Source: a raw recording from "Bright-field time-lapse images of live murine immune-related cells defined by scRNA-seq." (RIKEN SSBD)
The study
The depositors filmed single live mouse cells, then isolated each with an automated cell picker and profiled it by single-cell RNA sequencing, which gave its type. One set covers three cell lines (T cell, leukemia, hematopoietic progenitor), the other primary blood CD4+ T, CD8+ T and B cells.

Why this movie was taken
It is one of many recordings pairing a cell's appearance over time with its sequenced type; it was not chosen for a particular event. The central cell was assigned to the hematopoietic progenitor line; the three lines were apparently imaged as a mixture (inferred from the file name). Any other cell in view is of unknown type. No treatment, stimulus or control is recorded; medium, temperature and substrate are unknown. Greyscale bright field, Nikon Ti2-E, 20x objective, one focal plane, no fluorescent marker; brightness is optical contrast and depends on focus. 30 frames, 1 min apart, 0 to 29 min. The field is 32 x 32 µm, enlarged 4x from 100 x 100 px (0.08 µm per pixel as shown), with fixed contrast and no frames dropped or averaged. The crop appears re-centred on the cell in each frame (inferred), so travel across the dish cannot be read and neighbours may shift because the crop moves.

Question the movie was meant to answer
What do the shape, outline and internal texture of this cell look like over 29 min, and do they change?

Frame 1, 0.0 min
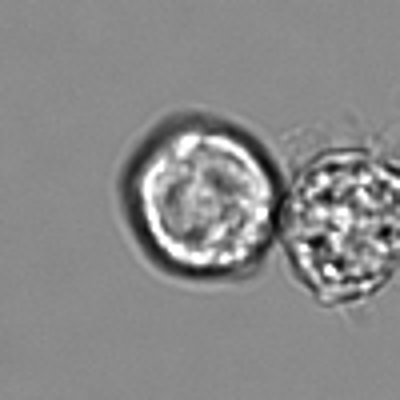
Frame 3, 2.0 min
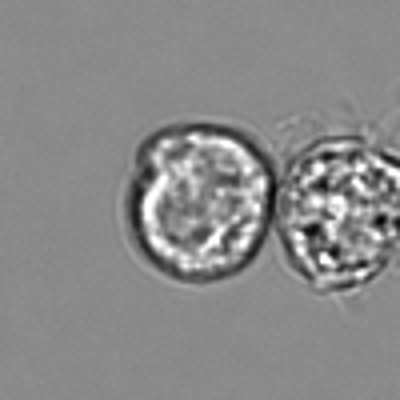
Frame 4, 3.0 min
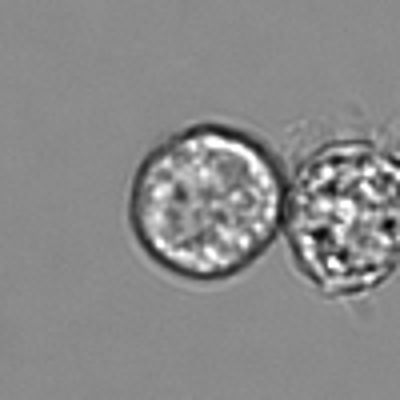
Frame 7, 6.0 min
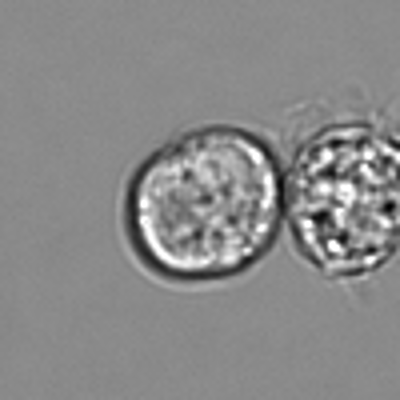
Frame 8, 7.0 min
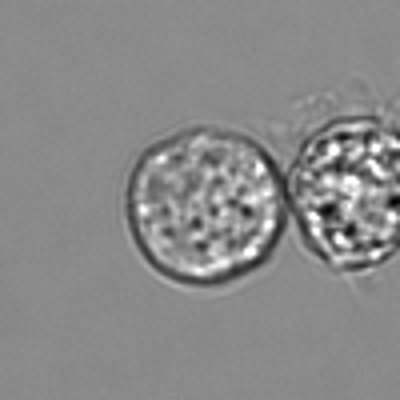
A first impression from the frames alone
The neighbour's granules stay locked in one pattern for over 20 min, then rearrange within about 5 min and a pale margin forms. Frames: individual bright and dark granules in the neighbour can be matched from frame 1 to about frame 24 with almost no relative motion. Granules near the lower margin shift at frame 25, dark bars form at frame 26, and a curved dark band at frames 27-28. At frames 29-30 the granules form an inner ring inside a smooth, pale margin, and the cell is visibly wider. Established: live cytoplasm normally shows granule jitter and transport, so a locked pattern suggests a jammed, gelled, tethered or metabolically depressed interior. Inference: sudden mobility with a clear margin fits release from adhesion, broad blebbing, or the start of swelling injury. The long silent phase with an abrupt switch is not explained by the background, and this cell type is unassigned.

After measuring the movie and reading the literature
A frozen-looking cell suddenly swells and clears
In one cell touching the filmed cell, the contents showed almost no movement for about 23 minutes and then, within about five minutes, rearranged while its surface threads vanished and it became rounder, wider and paler, which looks like a dead or dying cell swelling but was not tested with any marker of death.

This is one event in one cell: a bystander of unknown type touching the filmed progenitor cell, granular, angular and fringed with fine threads. Nothing in the record tests whether it was alive.

Its interior is nearly still. After registration, granules in frames 2-15 lie a median 0.01-0.09 µm from their place in frame 1, and those in frames 17-24 a median 0.01-0.10 µm from frame 16, below a third of a raw pixel, with no rotation. The lock is not perfect: residuals fluctuate, the worst tenth reach 0.23 µm, and they creep up before the switch. In the same images the central cell's texture is largely replaced every minute (median match 0.38), as in 5 of 5 other movies (0.33-0.53). Sampling once a minute cannot exclude fast jitter around fixed positions.

The pattern then breaks. At frame 25 all parts shift by 0.2-0.4 µm, most at the lower margin. Dark bars and a curved band follow in frames 26-28, when granules can no longer be matched above chance. The threads disappear, the outline rounds, the diameter goes from about 11.4 to 13.5 µm, and outer-ring contrast falls from 54 to 20 while the core falls from 50 to 43. The size figure is the weakest: it needs hand-picked rim points on a cell cropped at the top, and two automatic outlines did not show it.

Could the recording itself produce this? Copied frames are excluded by the active central cell. The depositors' re-centred crop moves the neighbour but cannot rearrange it. The 4x enlargement limits accuracy but averages no frames. Focus matters more. Yet the central cell's rim was as dark at frame 1 without such a change, and blurring frame 24 strongly enough to mimic the pale margin also erases the core, which did not happen. A focus stack would settle it; none exists.

The best reading, at about 0.65, is a dead or dying cell, still and tethered, that swells late and clears around its nucleus. That is inference. A living cell that lets go and blebs broadly remains possible. The nearest opened work is on pyroptotic macrophages, where movement and mitochondrial activity stop and swelling follows, before lysis (PMC5682879). What is left as new is only the length of the still phase, in a single cell.

The record does not mention the event, and no paper was found. The first reader's observation stands; its swelling-injury reading is favoured but untested, and release from adhesion occurs in the same minutes.

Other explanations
1) Living, quiescent or jammed cell that lets go of the substrate and resumes broad blebbing or spreading: about 0.22. For: threads go as the pattern breaks; granules keep contrast in frames 25-27. Against: 1 of 1 locked cell versus 6 of 6 measured living cells that all lose texture correlation quickly; end state is round and pale, with the inner pattern fairly stable at 29-30 (0.81). Not excluded.
2) Focus change or the cell rolling into another plane: about 0.10. For: single focal plane; soft right rim at frame 30; central cell's rim is dark and broad at frame 30. Against: the central rim is as dark at frame 1 (-112 versus -107) without such a change, and over frames 1-24 rim darkness does not predict the neighbour's match (r=-0.17); simple blurring of frame 24 that lowers the outer-to-core contrast ratio to 0.57 also cuts core contrast from 50 to 18, whereas at frame 30 the ratio is 0.46 with core at 43. Gaussian blur is only a rough stand-in for bright-field defocus, and no focus stack exists, so this is not closed.
3) Repeated or spliced frames: under 0.01, since the central cell changes in every frame.
4) Which pathway (pyroptosis, necroptosis, ferroptosis, secondary necrosis, light or handling damage, contact with the central cell): cannot tell; these are sub-cases of the main explanation.

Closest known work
Nearest: PMC5682879 (opened, passages read). Mouse macrophages in pyroptosis stop moving and lose mitochondrial activity as the membrane becomes permeable, swell, and lyse as a separate step. Same: arrest, then swelling. Differs: arrest there coincides with the start of swelling and is scored from ruffling; here a still phase of about 23 min at granule level precedes any visible widening, with unknown trigger and cell type. Left as new: only that long still phase, in one cell.
PMC8508806 (opened, passages read): Jurkat T cells; blocking myosin lowers internal dynamics and stabilises features, ATP depletion gave similar spatial results. Living cells, seconds scale, no switch.
PMC9047449 (opened, passages read): phase imaging of apoptotic and necrotic epithelial cells; necrosis with swelling and lower central phase, apoptosis with a sharp nuclear edge. 6-min sampling, peroxide; no granule locking in the passages read.
PMC12384366 (opened, passages read): HeLa cells; spines and more filopodia in apoptosis, abrupt loss of adhesion in necrosis. Treated, adherent cells.
PMC7556867 (opened, passages read): ATP falls within about 2 h of caspase-3 activation; a possible cause of arrest only.
PMC11174527 (opened, passages read): background on label-free death shapes.

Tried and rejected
Watershed outline: swallowed the surface threads and showed no size trend. Automatic polar outline: usable to about frame 25, caught the inner ring at frames 29-30; hand-picked rim points used instead for frames 24 and 28-30. Displacements after frame 25: dropped, match scores within the null. "Lower margin first": only partly borne out, all thirds move at frame 25. Repeated frames: rejected. Focus drift as cause of the locking or of the whole late change: tested by rim darkness and by synthetic blur, not supported but not closed without a focus stack.

